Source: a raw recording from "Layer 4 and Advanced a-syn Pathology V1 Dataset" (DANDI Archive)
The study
Alpha-synuclein preformed fibrils, which seed Lewy-like aggregates, were injected into mouse primary visual cortex (V1). Neuronal calcium was then imaged there in living mice to follow activity in layer 4 (3-6 months after injection) and, in another mouse line, at an advanced stage of pathology.

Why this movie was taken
It is one of many runs in the collection, not chosen for what it shows, and may be uneventful. Scnn1a-Cre:GCaMP8s mouse 1273 was imaged by two-photon microscopy 3 months after injection; the file does not say whether it received fibrils or was a control. GCaMP8s, mainly in layer 4 excitatory neurons, brightens when they fire and does not label aggregates. The run is labelled DG, read as drifting gratings; stimulus times are not stored. Left: fluorescence. Right: rise above baseline (dF/F against each pixel's 30th percentile in this clip), black 0% to white +50%; fine speckle is noise, embossed edges are tissue motion. The clip covers 59.6 s in 150 frames, each averaging 4 raw frames taken at 10 Hz (about 0.4 s per frame), so faster events are blurred. Frames were rigidly aligned and lightly smoothed; bleaching was not corrected. Spatial scale is not recorded.

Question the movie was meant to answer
Which neurons in this field, if any, change in calcium during the visual stimulation run, when, and are the changes isolated or shared?

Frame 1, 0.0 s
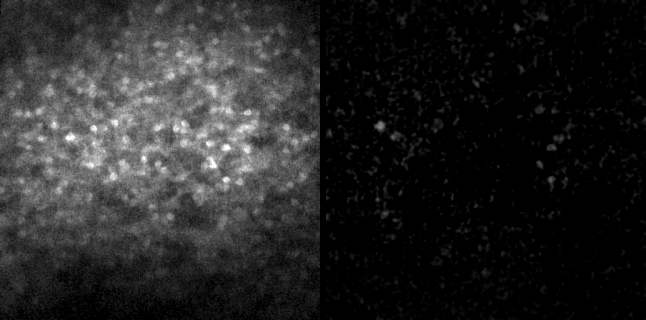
Layer 4 excitatory neurons of primary visual cortex are the main cells here, a dense population of small somata sitting in a haze of GCaMP8s-filled neurites and out-of-focus cells. Layer 4 is V1's main input stage: thalamic axons from the lateral geniculate drive these neurons, which excite one another and layer 2/3, while unlabelled inhibitory interneurons restrain them. When a cell fires, calcium enters through voltage-gated channels, binds the sensor and is then pumped out, so each burst should appear as a quick rise and a slower decay. Drifting gratings would be expected to recruit cells tuned to a given orientation or direction. The wider study asks whether seeded alpha-synuclein alters this activity, but this animal's treatment is unknown and aggregates are unlabelled.

At the start the population is mostly near its baseline. Many somata are visible in the fluorescence, yet few stand out in dF/F: one compact cell with a moderate rise, a weaker neighbour, and a loose group of faint somata on the opposite side of the field. These are probably sparse firing or calcium left from earlier spikes; a single frame cannot separate them. Standing brightness alone is not evidence of firing, since it also reflects sensor expression, resting calcium and focus.

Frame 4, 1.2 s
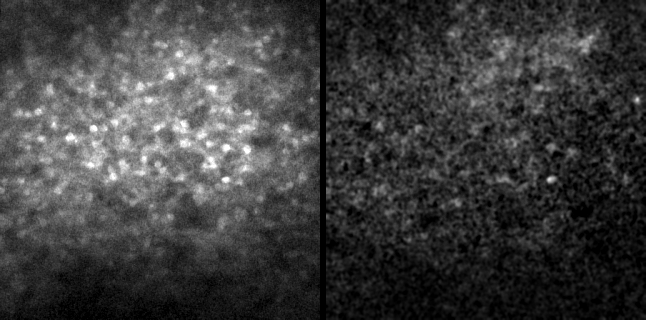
Layer 4 is moving from sparse, cell-by-cell activity into a weak rise shared across much of the field. The diffuse dF/F increase appears first on one side at about 0.8 s and by 1.2 s covers most of the labelled tissue, still strongest where it began. Because it fills the space between somata, it probably reports calcium in the mesh of dendrites and local axons, plus out-of-focus cells, as many neurons receive common drive. A grating onset or a change in arousal could supply that drive. Stray light seems less likely, since it should raise dF/F most in the dimmest tissue, which rises less than the haze. Some paired bright and dark edges suggest slight movement.

Individual somata differ: one in the earlier loose group is climbing, another at the edge of the field flares at 1.2 s, and the compact cell active at the start fades, consistent with calcium clearance after earlier spikes.

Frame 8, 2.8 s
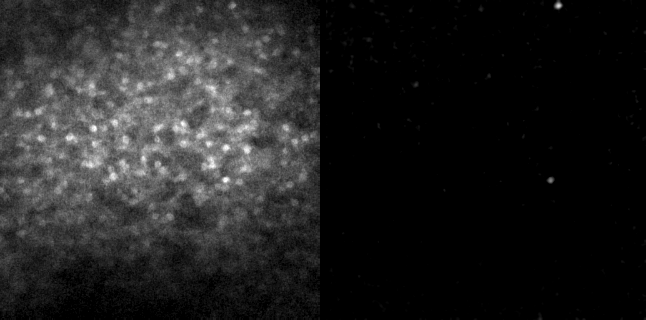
The shared rise in layer 4 peaks near 1.6 s and then collapses, leaving almost all the tissue at or below its baseline by 2.8 s while a few neurons stay active. The return within about a second fits a brief bout of common drive ending, with pumps clearing calcium from neurites and recurrent inhibition probably helping. The dimmest tissue falls by nearly the same fraction, so a brightness change is not excluded, but out-of-focus neurites there could share the drive; the somata keep the same fine pattern, which argues against a large focus shift.

Single cells follow their own time courses. The loose-group soma that was climbing stands furthest above its surroundings at 2.0 s and has lost only about a quarter of that by 2.8 s, so most of its apparent fading is the haze draining away around it; it was probably still firing or slowly clearing calcium. A nearby soma brightens more briefly at 1.6 s. Another, at the edge of the field, appears at 2.0 s and keeps rising as the population signal falls, so its firing is probably independent of the shared event. Without stimulus times, visual drive cannot be assigned.

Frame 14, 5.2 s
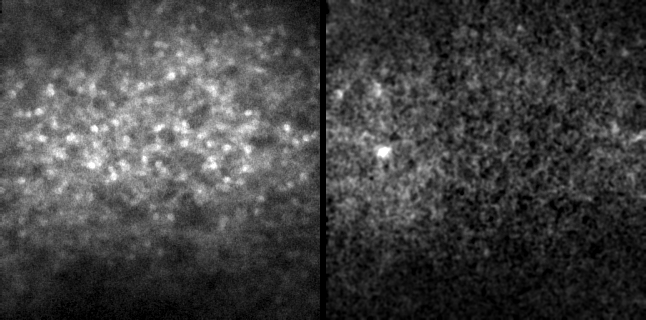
Layer 4 activity shifts to a different local group: the two neurons still active at 2.8 s fade by 3.2 to 3.6 s, and another soma across the field becomes the strongest responder. It emerges at 4.4 s and is near its full height at 4.8 to 5.2 s. jGCaMP8 sensors respond to single spikes within milliseconds (PMC10060165), so a signal that grows and holds for nearly a second probably means continued firing. A neighbour is weakly active at about 4.4 to 4.8 s and then fades, while two other nearby somata appear only at 5.2 s. The surrounding haze also rises on this side, consistent with shared local input to dendrites and axons or with out-of-focus cells, though the timing differs between cells.

The field-wide step at 3.6 s is probably a second round of shared drive. The tissue shifts slightly at that moment, but so small a sideways shift could not raise the haze by about 16% and dim tissue by 13% together, and the raised level lasts through 5.2 s. A change of brightness or depth remains possible.

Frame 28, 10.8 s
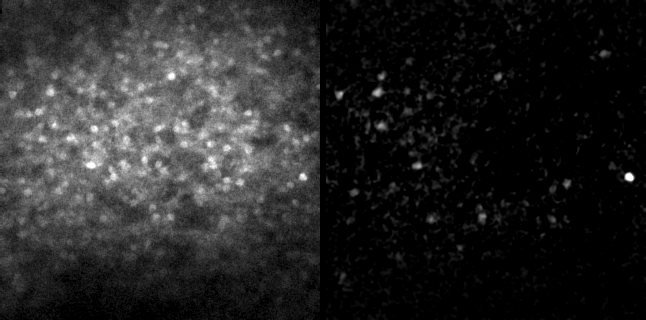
Layer 4 moves from one dominant neuron to a scattered ensemble whose members are active together. The strong soma of 5.2 s is highest at 5.6 s, fades sharply by 6.0 s and is nearly gone by 7.2 s, as expected when firing stops and calcium is cleared. Its two weaker neighbours remain active and strengthen by 8.0 s. A cell at the opposite edge, weakly active from 5.6 s, jumps within one frame at 8.4 s, becomes the strongest responder and stays high through 10.8 s, which probably requires repeated firing.

Between 8.0 and 8.8 s, several more somata brighten across the field. Two of them, far apart, are already weaker by 10.0 s, while others persist. This overlap suggests shared input reaching selected cells, possibly a grating: in mouse V1, neurons with different tuning are intermixed, with only weak clustering (PMC4974656). It comes about 4 s after the recruitment at 4.4 s.

At 10.8 s the background falls field-wide while the active somata remain. Similar low points came near 3 and 7 s, so the haze may be waxing and waning with a regular shared drive. Dim tissue falls too, so a brightness change is not excluded, but the rhythm favours drive that pauses and returns.

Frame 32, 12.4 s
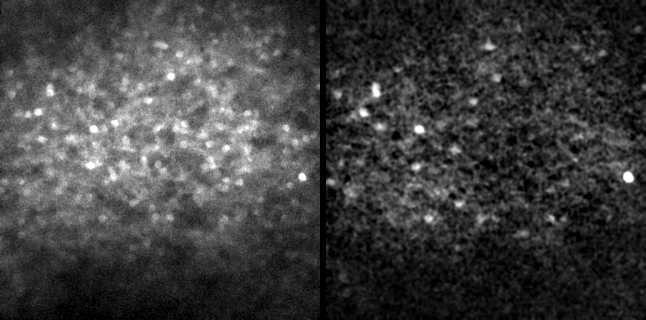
Layer 4 passes from one active ensemble to a partly different one, while a few neurons fire through the change. Several somata active at 10.8 s weaken by 11.2 s, as expected when firing slows and calcium is cleared. The edge neuron stays strong throughout and is brightest again at 12.4 s, so its firing has probably been renewed or sustained for several seconds.

From 12.0 s new members join, about 4 s after the recruitment at 8.0 s. A soma barely above baseline at 11.6 s becomes one of the strongest by 12.4 s, a cell on the same side climbs with it, and another brightens directly against an already active soma. Roughly fifteen somata are now above their surroundings, so the recruitment is shared but selective, consistent with a new grating or a recurrent bout.

The surrounding haze dips at 11.6 s and rebounds by 12.4 s, in step with this recruitment, while the tissue hardly moves. Neurite calcium carried by the same drive is therefore the likelier source, although dim tissue follows and a brightness change could add to it. The strongest somata far exceed this shift.

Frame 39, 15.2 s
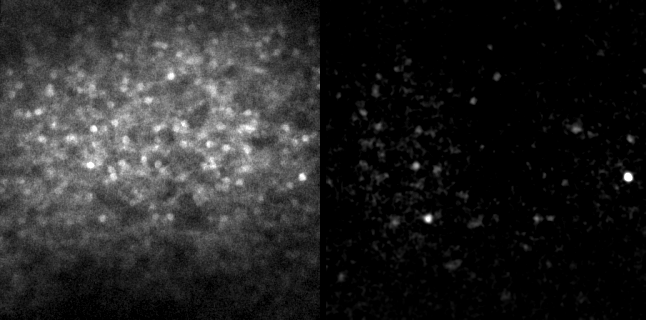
Layer 4 turns over its active ensemble again, then the shared signal drops away, leaving two strongly active neurons. The three prominent cells on one side at 12.4 s stay active through 13.6 s and have largely faded by 14.4 s, as expected when firing slows and calcium is pumped out. Meanwhile a weakly active soma strengthens from 13.2 s, peaks near 14.4 s and remains bright at 15.2 s. The edge neuron stays strong throughout, so it has probably fired repeatedly since about 8.4 s, outlasting several changes of ensemble. This makes a response to one brief grating less likely, though prolonged drive or high intrinsic excitability could explain it.

The haze builds until 14.4 s, most in labelled tissue, while a soma on the edge neuron's side brightens within it, consistent with shared neurite calcium. It has collapsed by 15.2 s, about 4 s after the 11.6 s low. Between 14.4 and 14.8 s, tissue between somata loses more (about 14%) than the somata (about 10%), which is why the somata look crisper. This fits the fading of diffuse neurite and out-of-focus calcium as common drive pauses, better than a focus shift, since the pattern of cells does not change.

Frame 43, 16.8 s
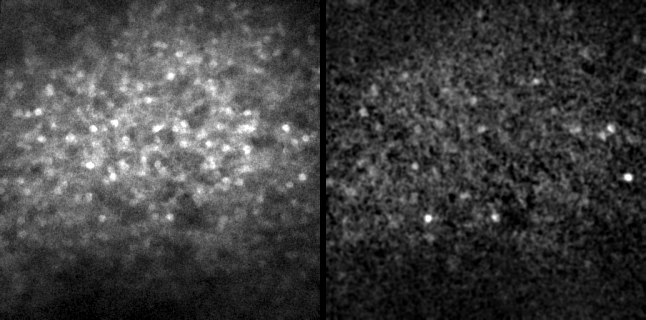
Layer 4 recruits a short-lived group of neurons while its two long-active cells continue, though the edge neuron is now winding down. One soma rises at 15.6 s and peaks around 16.0 s, when a central cell and another below the edge neuron's level also appear. The last is already weak by 16.4 s and the first two fade by 16.8 s, consistent with brief bursts followed by calcium clearance. Meanwhile, a cell near the edge neuron and one level with the other persistent soma strengthen into 16.8 s, so recruitment is staggered rather than synchronous. Common input with different response delays, or local recurrent excitation, could produce this.

The edge neuron still stands out in dF/F, but its fluorescence has dropped clearly since 15.2 s, so its firing has probably slowed.

The haze rebounds at 15.6 s as these cells are recruited, about 4 s after the previous rebound, and rises roughly twice as much between labelled somata as in dim tissue. Returning common drive is a better explanation than a focus or brightness dip. The further rise at 16.8 s is nearly equal in dim and labelled tissue, so it is weaker evidence.

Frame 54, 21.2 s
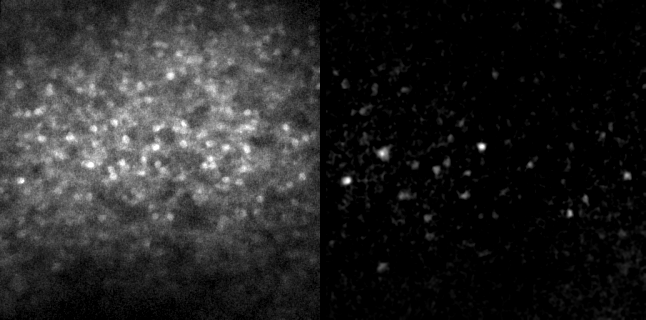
Layer 4 passes from the end of one long bout into the most synchronous recruitment so far. The two persistent neurons wind down first: by 19.6 s both are weak, as expected when repeated firing stops and calcium is cleared. Meanwhile a soma in the half of the field toward the edge neuron is strong from 18.4 to 19.6 s and has largely faded by 20.4 s, while a few central cells rise in between.

At 20.0 to 20.4 s, more than a dozen scattered somata rise together, at least five of them strongly. They include the neuron that dominated near 5 s and has been quiet since about 7 s, so single cells can be recruited again after a long gap. Such abrupt, scattered recruitment suggests shared input to selected cells, perhaps thalamic drive from a new grating amplified by recurrent excitation. It comes, like the rounds near 8, 12 and 16 s, at about a 4 s interval, which favours a repeated stimulus over random bouts.

By 21.2 s three of these neurons remain strong and others have weakened, so the shared start gives way to different firing durations or response sizes. The haze dips in that frame and partly returns at 21.6 s, too brief a change to read. The far-edge responder remains plainly bright in fluorescence, supporting real calcium entry.

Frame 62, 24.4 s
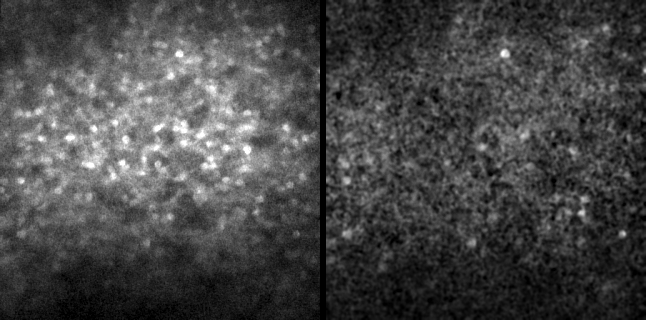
Layer 4 ends its synchronous bout, passes through a quiet spell, then begins recruiting a mostly different set of neurons. The three strong responders of 21.2 s are still active at 21.6 s but weak by 22.4 s, and they stay weak when the background partly recovers at 22.8 s. Their decay is therefore probably real: firing has slowed and calcium is being cleared.

Few cells stand out at 22.8 to 23.2 s. By 24.0 s a close pair brightens, one of them a member of the earlier ensemble, along with a soma farther toward the same edge in sparsely labelled tissue. At 24.4 s another, distant soma rises sharply within one frame, in fluorescence as well as dF/F, which fits a sudden burst. Recruitment is again staggered.

The haze rises over the same period, more in labelled tissue than in the dimmest region, consistent with shared drive reaching dendrites and axons. The quiet spell and this rise keep the roughly 4 s spacing of earlier rounds, as a repeated grating would. A brightness change could add to the haze, and spontaneous or arousal-linked drive is harder to fit to so regular a beat.

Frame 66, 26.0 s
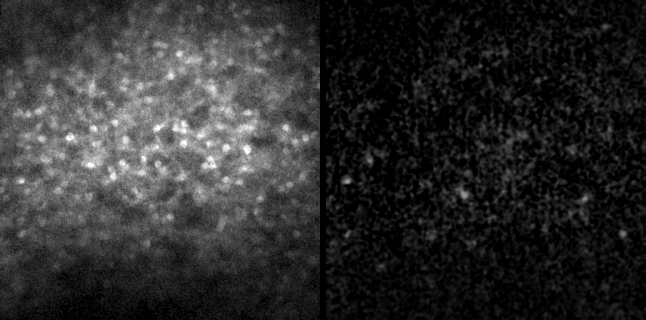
Layer 4 completes the bout that was building at 24.4 s: different neurons join and leave over about a second, with the broadest overlap at 25.2 s. The soma that rose abruptly at 24.4 s is already weaker at 24.8 s and nearly gone by 25.2 s, which fits a short burst followed by calcium clearance. The close pair gains a third active neighbour, and all three are bright together at 25.2 s before weakening at 25.6 s. Near the opposite edge, a soma climbs from 24.4 s, peaks around 25.2 to 25.6 s and is still detectable at 26.0 s. It was also among the strong responders near 21 s, so it has now answered two successive rounds. A cell on the same side flares mainly at 25.2 s. Local clustering within a distributed ensemble fits shared input plus recurrent excitation, though neither is shown directly.

The haze falls steeply by 26.0 s, a little more in labelled than in dim tissue, as in the ends of earlier rounds, so common drive has probably paused. A central soma is now faintly distinct, only a few percent above its surroundings, so new firing there is uncertain.

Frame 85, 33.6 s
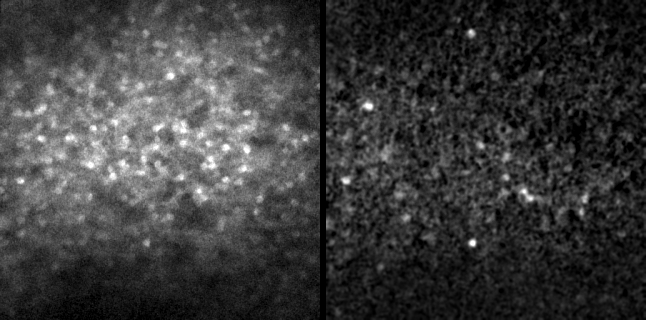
Layer 4 goes through two more rounds of recruitment, near 28 and 32 s, separated by lulls. The central soma faintly visible at 26.0 s persists to 27.2 s and is lost by 27.6 s. At 28.4 s two neighbouring cells are bright; one fades quickly and the other slowly. By 28.8 to 29.6 s others join, among them the soma that burst at 24.4 s. Almost none stand out at 31.2 s. The haze rises and falls with these rounds, including in dim tissue; shared neurite calcium probably contributes, and because dF/F is cut off at zero the low points could hide weak activity.

Between 31.6 and 32.0 s, widely separated neurons become active almost together, including one at the sparsely labelled margin that also brightens clearly in fluorescence, supporting real calcium entry. Slight movement streaks the 32.0 s frame but cannot produce these compact, lasting signals. By 33.6 s this cell remains visible while two central cells have faded. Two distant somata and a close pair have joined, so a shared start again gives way to staggered recruitment. The soma near one edge that answered the 20 and 25 s rounds does so again near 29 and 32.4 s, four rounds in succession. Rounds about 4 s apart fit a repeated stimulus.

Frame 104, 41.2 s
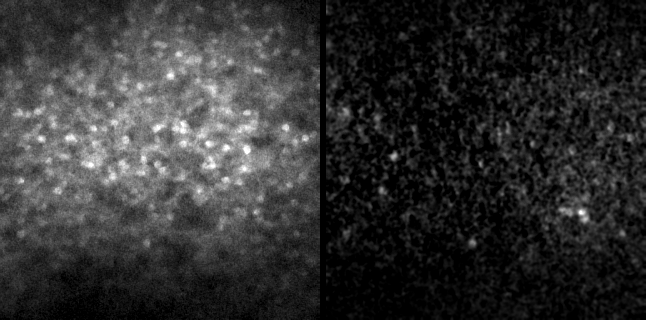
Layer 4 ends the 33.6 s bout, passes through a lull and then recruits a largely different set of neurons in two rounds about 4 s apart. By 34.8 s the edge neuron and the other distant responders have weakened or disappeared, as expected when firing slows and calcium is cleared, but one member of the close pair remains strong. At 36.0 s almost no soma stands out. The haze rises on one side while the other darkens, which could be local neurite activity or a slight tilt.

At 36.4 s one soma jumps within a frame to more than 40% above its surroundings. A close neighbour, another cell toward the same edge and a small group across the field are active with it by 37.6 s, consistent with shared input. The first soma is lower, but still plain, through the background drop at 38.8 s, is bright again at 40.0 s and weaker by 41.2 s, so it probably fired in two bouts while its partner fell silent. The sparse-margin cell returns weakly at 37.2 s, which suggests a second bout. From 40.4 s a second round brings in other cells, and by 41.2 s the small group across the field, faint at 40.0 s, becomes the strongest, probably through renewed firing.

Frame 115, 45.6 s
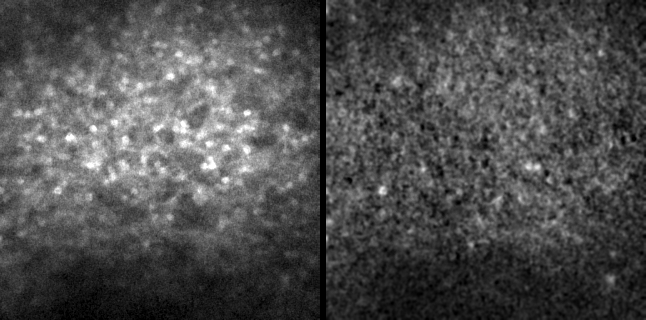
Layer 4 falls to its quietest state since the last lull, then recruits new neurons as the whole-field signal climbs. The small group that dominated at 41.2 s is much weaker by 42.0 s and has essentially disappeared by 42.8 s, consistent with a short burst ending and calcium being cleared. One soma on the opposite side remains faintly visible even at the 43.2 s minimum. It is the neuron that jumped at 36.4 s, so it has been firing or clearing calcium for about seven seconds across two rounds. The minimum also darkens dim tissue and, with dF/F cut off at zero, could hide weak activity elsewhere.

From 44.0 s the haze rises steadily, again about 4 s after the previous rise. Several somata stand out at 44.8 s but no longer do by 45.6 s, when an adjacent pair, a distant soma active at 40.8 to 41.2 s and another in sparsely labelled tissue become prominent. This staggered turnover fits common input reaching different cells at different times. The haze probably includes neurite calcium under the same drive; paired bright and dark spots show that slight movement is present, but the cell pattern stays in register.

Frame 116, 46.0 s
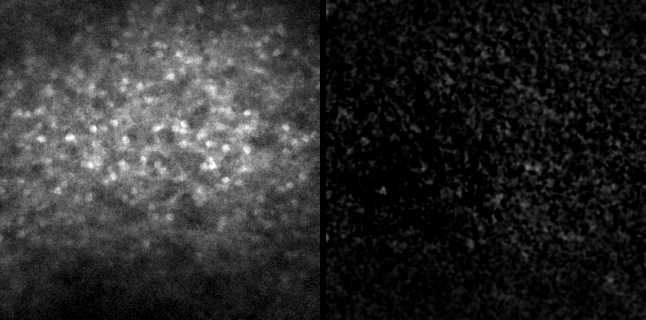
Layer 4 shows no clear new recruitment here, and the neurons active at 45.6 s are probably winding down. The distant soma has lost about half its rise above its surroundings and is dimmer in fluorescence too, so some of its loss is probably real: firing has slowed or stopped and calcium is being cleared, which GCaMP8s is fast enough to begin reporting within 0.4 s. The adjacent pair and the soma in sparsely labelled tissue also remain just detectable, so their calcium has probably not fully returned to baseline.

The haze that built over more than a second drops in one frame. It falls slightly more between labelled somata (about 14%) than in dim tissue (about 11%), and the cells keep the same pattern, so a focus or tilt change is unlikely to be the main cause. Calcium transients are especially rapid in thin dendrites and axons, and these sensors give strong neuropil signals (PMC10060165), so the end of a round of shared drive can explain much of the fall. A brightness change cannot be excluded from one frame. Because dF/F is cut off at zero, weak firing could be hidden.

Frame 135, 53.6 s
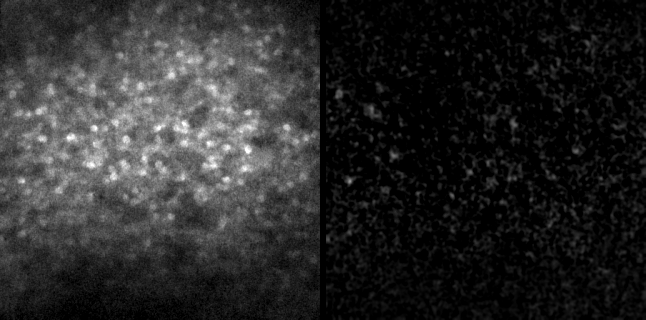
Layer 4 stays mostly quiet, with two weak rounds of recruitment about 4 s apart and brief bursts in single neurons between them. By 48.4 s hardly any soma exceeds baseline, and the whole field is low, so slow bleaching this late in the clip, together with the cut-off at zero, may hide weak firing.

From 48.8 to 49.6 s several widely separated neurons are active together, consistent with shared input to selected cells. From 50.0 to 51.2 s a soma in sparsely labelled tissue has its own transient. By 51.2 s the first group has largely faded, as expected after brief firing, and a different neuron stands almost alone, with a weaker one below the field's centre. The prominent cell brightens clearly in fluorescence as well, so calcium has probably entered during a burst, and it is back near baseline by 52.4 s.

From 52.8 to 53.6 s the haze rises again and a modest group appears toward that neuron's side, with some members also brighter in fluorescence. Across the field, weak signals suggest that one or two cells of the earlier group are recruited again. The spacing fits a repeated grating, though these rounds are much weaker than those of the first half.

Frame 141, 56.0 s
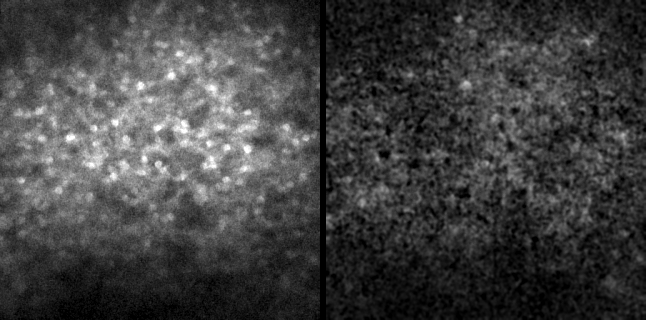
Layer 4 falls to a handful of active neurons, then begins a weak new recruitment beneath a field-wide rise. Most of the 53.6 s group disappears by 54.4 s, but one edge soma stays detectable to 54.8 s, while a cell across the field strengthens at 54.4 s and then fades, as expected after a brief burst followed by calcium clearance. A third soma, below the field's centre, remains distinct at 55.2 s, when almost everything else is below baseline. It was also active at 51.2 to 51.6 s and rises afresh here, so it has probably fired again. These staggered time courses look isolated rather than shared.

One soma reappears from the background at 55.6 s and persists at 56.0 s, when two others stand out, suggesting new firing in separate cells. The haze swings from one of its lowest points at 55.2 s to well above baseline at 56.0 s, more in labelled tissue than in dim tissue and with hardly any movement. It keeps the roughly 4 s spacing of earlier rounds, so returning common drive in neurites probably explains much of it, although a brightness change could add.

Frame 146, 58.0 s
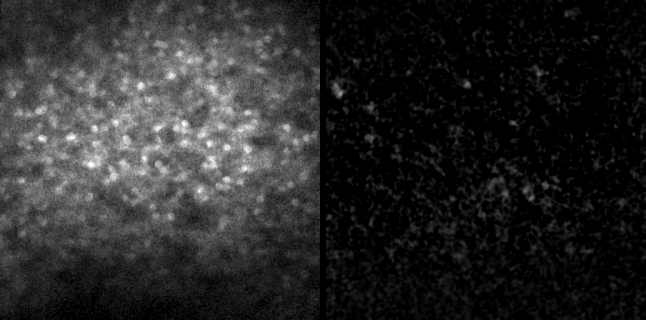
Layer 4 sustains one neuron through about a second and a half of activity while others join more briefly, so firing is mostly isolated with one short overlap. The soma already rising at 56.0 s strengthens by 56.4 s, stays bright through 57.6 s and weakens at 58.0 s. Its firing was therefore probably repeated, then slowed while calcium was cleared. At 56.4 s two neurons on its central side brighten within one frame and are weaker by 56.8 s, which fits brief bursts, perhaps from shared input.

Across the field, another soma rises at 57.6 s in both dF/F and fluorescence, supporting real calcium entry. At 58.0 s the haze drops abruptly, by more between labelled somata (about 9%) than in the somata or dim tissue (about 6%). It does so some 2 s after its rise, as in many earlier rounds, so a pause in shared drive is probably part of the cause. A soma at that side's edge nevertheless emerges against the falling background. It was last active near 54 s, which suggests it has fired again, while weak cells below centre remain ambiguous.

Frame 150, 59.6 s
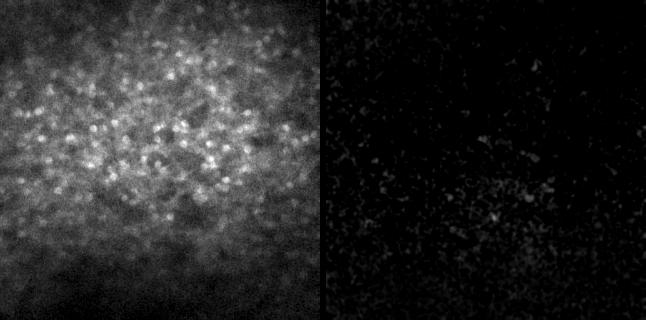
Layer 4 ends the clip with its last clear responders falling silent and only weak activity left in a few cells. The edge soma that emerged at 58.0 s, and another nearer the centre, remain visible at 58.4 s although the background is almost entirely below baseline, so both were probably firing or still clearing calcium. The central one is lost by 58.8 s, and the edge cell fades then and is gone by 59.2 s, consistent with brief, separate bursts. One soma below the centre appears faintly at 58.8 s and again at 59.6 s, with weak neighbours, but these rises barely exceed the noise.

The broad haze at 59.2 s lasts a single frame, rises about as much in dim as in labelled tissue and carries streaked edges, so movement or a brightness change explains it better than shared firing.

Across the clip, the clearest calcium changes are in single neurons and small scattered groups, notably around 20 s. The haze also waxes and wanes about every 4 s, in step with many of the recruitments, as a repeating visual stimulus would produce, but without stimulus times no response can be tied to a particular grating.

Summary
Layer 4 excitatory neurons in V1 receive thalamic and recurrent input, and firing lets in calcium that GCaMP8s reports until it is cleared. Over 59.6 s, most labelled neurons stayed near baseline while small, changing sets became active. One soma dominated near 5 s and returned at 20 s. A scattered ensemble formed from 8.0 to 10.8 s, and partly different members joined at 12.0 to 12.4 s. One edge neuron, weakly active from 5.6 s, jumped at 8.4 s, stayed strong to about 15.6 s and was weak by 19.6 s, which suggests repeated firing. More than a dozen scattered neurons rose together at 20.0 to 20.4 s, the most synchronous recruitment. Further rounds came near 24 to 25, 28 to 29, 32, 36 to 37, 41, 45, 49, 53 and 56 s, weaker toward the end. The haze between cells rose and fell with a period of 4.0 s, with its low point 2.4 to 3.6 s into 13 of 15 cycles. Single-frame swings off this beat, as at 59.2 s, are less trustworthy.

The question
Partly answered. Individual neurons clearly change, and the changes are both isolated and shared. The edge neuron (8.4 to 15.6 s), the sharp burst at 24.4 s and the single responder at 51.2 s show cell-specific rises. Scattered groups at 12.4, 20.0, 25.2, 32.0, 37.2 and 49.2 s show overlapping activity in selected cells, often with different onsets and durations. The whole-field rhythm is probably shared, visually paced activity. It carries about a third of the field's variance. In the mean it is a rise lasting about 2 s and a fall, and new somatic activity tends to begin at the start of each cycle. A 4.0 s component also appears in five other runs of this type, including other mice, roughly aligned to the start of recording, as a programmed stimulus would be. Tissue position has no such rhythm, and the swing is nearly proportional to brightness, so added monitor light or sideways movement does not explain it; neurite calcium does, since neuropil in mouse V1 responds strongly and coherently to gratings (PMC5519560). Brightness or depth changes may still add to single frames. Without stimulus times, no cell can be assigned an orientation, and no ensemble clearly repeated after a fixed number of cycles. The movie cannot show an effect of fibrils.

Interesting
1. Layer 4 keeps a 4 s beat, but different neurons answer from one round to the next. One edge soma answered four rounds, near 20, 25, 29 and 32 s, while others joined once. Gratings of changing direction reaching differently tuned cells could explain this, as could trial-to-trial variability. I am confident of the rhythm and moderately confident that the stimulus sets it. Stimulus times, repeats of each direction and a blank-screen run would test it.

2. One edge neuron rose about 90% and outlasted several rounds. It could have unusual excitability, prolonged drive or early pathology. I am confident of the long signal but not of its cause. Repeat imaging with stimulus times, targeted electrical recording and later aggregate staining of the same cell would test this.

3. Many somata are bright in fluorescence yet show little dF/F, as at 46.0 s. They may express more sensor, have raised resting calcium or be poorly driven here. The mismatch is clear but its meaning is uncertain, since steady firing would be absorbed into the baseline. A calcium-independent reference label, lifetime measurement of resting calcium and a wider stimulus set would help.

